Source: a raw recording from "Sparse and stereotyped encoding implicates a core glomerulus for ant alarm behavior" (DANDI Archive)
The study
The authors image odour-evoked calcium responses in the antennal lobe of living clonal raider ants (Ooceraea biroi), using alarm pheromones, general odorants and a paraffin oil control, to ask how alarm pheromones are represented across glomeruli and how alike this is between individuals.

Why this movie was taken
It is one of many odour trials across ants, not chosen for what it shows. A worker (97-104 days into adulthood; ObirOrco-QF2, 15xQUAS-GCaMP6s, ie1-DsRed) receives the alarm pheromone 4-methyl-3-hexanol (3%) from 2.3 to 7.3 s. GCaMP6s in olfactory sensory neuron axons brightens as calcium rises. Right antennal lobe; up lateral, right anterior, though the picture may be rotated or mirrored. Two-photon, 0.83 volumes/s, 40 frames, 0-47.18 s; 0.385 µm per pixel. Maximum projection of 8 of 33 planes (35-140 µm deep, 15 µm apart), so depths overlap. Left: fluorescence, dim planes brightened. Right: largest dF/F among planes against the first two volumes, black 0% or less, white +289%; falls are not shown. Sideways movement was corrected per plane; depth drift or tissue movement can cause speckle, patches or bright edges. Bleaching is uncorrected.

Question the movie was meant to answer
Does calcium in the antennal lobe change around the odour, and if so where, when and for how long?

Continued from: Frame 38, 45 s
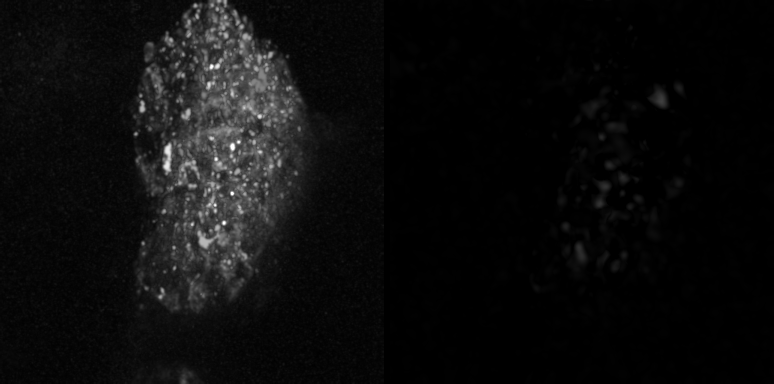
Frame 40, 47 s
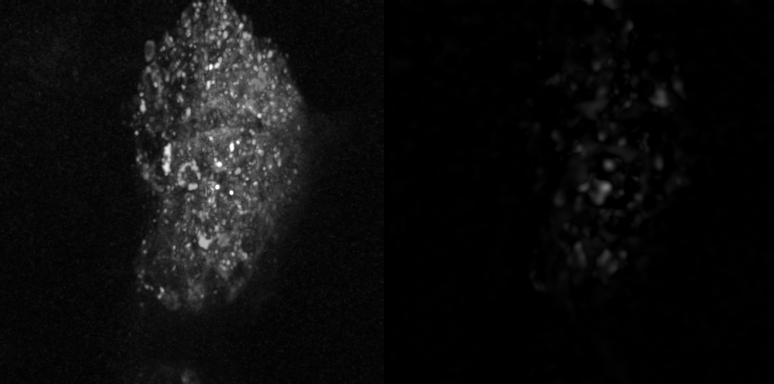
The receptor neurons of the strongest glomerulus still show a weak residual signal almost 40 s after nominal odour offset. Their core keeps its place and stays near +70% from 45 to 47 s, so any remaining clearance is too slow to read here. The terminals may not have fully reset, but a lasting depth offset could supply part of this remnant.

The brain probably shifts again: the ring-shaped glomerulus sharpens by 47 s as faint patches spread across the lobe. The patch beside the mid-lobe focus rejoins, brightens at 46 s and now outshines the strongest core. Because its rise accompanies that redrawing, so long after the odour, renewed sensory input is unlikely and most of its late signal probably comes from displaced terminals. The mid-lobe glomerulus itself is no longer distinct from the specks.

Overall, one glomerulus responds convincingly, appearing by 6 s, largest at about 10 s and declining slowly, most steadily after 17 s. The mid-lobe glomerulus rises and falls nearly in step with it at a lower level, so it very probably responds too. Sparse recruitment is the best reading for the sampled planes, although movement could hide weaker responses and unsampled depths could hold others.

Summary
In this ant, olfactory sensory neurons carry odour-driven spikes from the antenna to the glomeruli, where calcium enters their terminals and triggers transmitter release; GCaMP6s reports this sensory input. The terminals were at rest at 0 s and showed no convincing response through 5 s. Receptor neurons feeding one glomerulus near the lobe edge then loaded with calcium, faintly at 6 s and strongly by 7 s. Their core reached the map's ceiling at 8 s and was largest at about 10 s, after nominal odour offset. It was smaller by 12 to 15 s, shrank steadily after 17 s, fell below the ceiling by 24 s, then halved about every 11 s to a weak remnant near +70% at 47 s. A weaker mid-lobe focus, about +210% at 10 s, rose and fell nearly in step with it; signals below it from about 8 s probably marked further responding glomeruli. Firing that outlasted the pulse, slow calcium clearance and GCaMP6s decay could all have prolonged the signal. The brain also shifted repeatedly, producing widespread faint patches, and probably never fully regained its baseline depth.

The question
The movie largely answers it. Calcium clearly rises in one glomerulus near the lobe edge, from 6 s until at least about 42 s; the 47 s remnant is too close to what movement produces to call. The mid-lobe glomerulus very probably responds from about 7 s to about 31 s. The patch beside it is ambiguous: its late signal, brightest in the map at 47 s, follows depth. A second trial of the same odour in this ant lights the same two glomeruli, with a similar slow decline, and two other ants show a comparable edge focus with a weaker one in mid-lobe. With 4-methyl-3-heptanol at 3%, this ant's lobe shows similar movement patches but no such edge focus, so movement alone does not create it. Recruitment looks sparse, as reported for two other alarm pheromones in this species (PMC11265976). Only eight planes are shown, movement could hide weak responses, falls are invisible, and no paraffin oil trial was available for comparison. Average lobe fluorescence drops about 15% by the end, through bleaching or defocus, so late rises may be underestimated.

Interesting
1. Calcium in the strongest glomerulus far outlasts the odour pulse, as it does in the repeat trial and, for a shorter time, in two other ants. Lingering odour, sustained receptor firing or slow clearance could explain this, perhaps prolonging the alarm signal. I am confident of the persistence, not its cause. Measuring odour at the antenna while recording sensilla, and varying pulse length, would separate these.

2. The response appears about 4 s after nominal onset, and other recordings with a response, including other ants, also begin at 6 to 7 s. Published work with this preparation treats the first five volumes as preceding the response (PMC11265976). The lag therefore probably comes from odour delivery, not this ant. The two main glomeruli rise in proportion, so I see no evidence for staggered recruitment at 1.2 s sampling. Faster imaging with measured odour arrival would test this.

3. The brain apparently shifts at 2 s, near odour onset, and often later. A similar displacement at 2 to 4 s, then recovery, occurs in another trial of this ant and in two other ants. It could reflect the change of air flow or a contraction of muscle or gut, and need not involve the odour. I am fairly sure of the movement, not its cause. Filming the body and tracking a calcium-insensitive marker during odour and paraffin oil trials would test it.

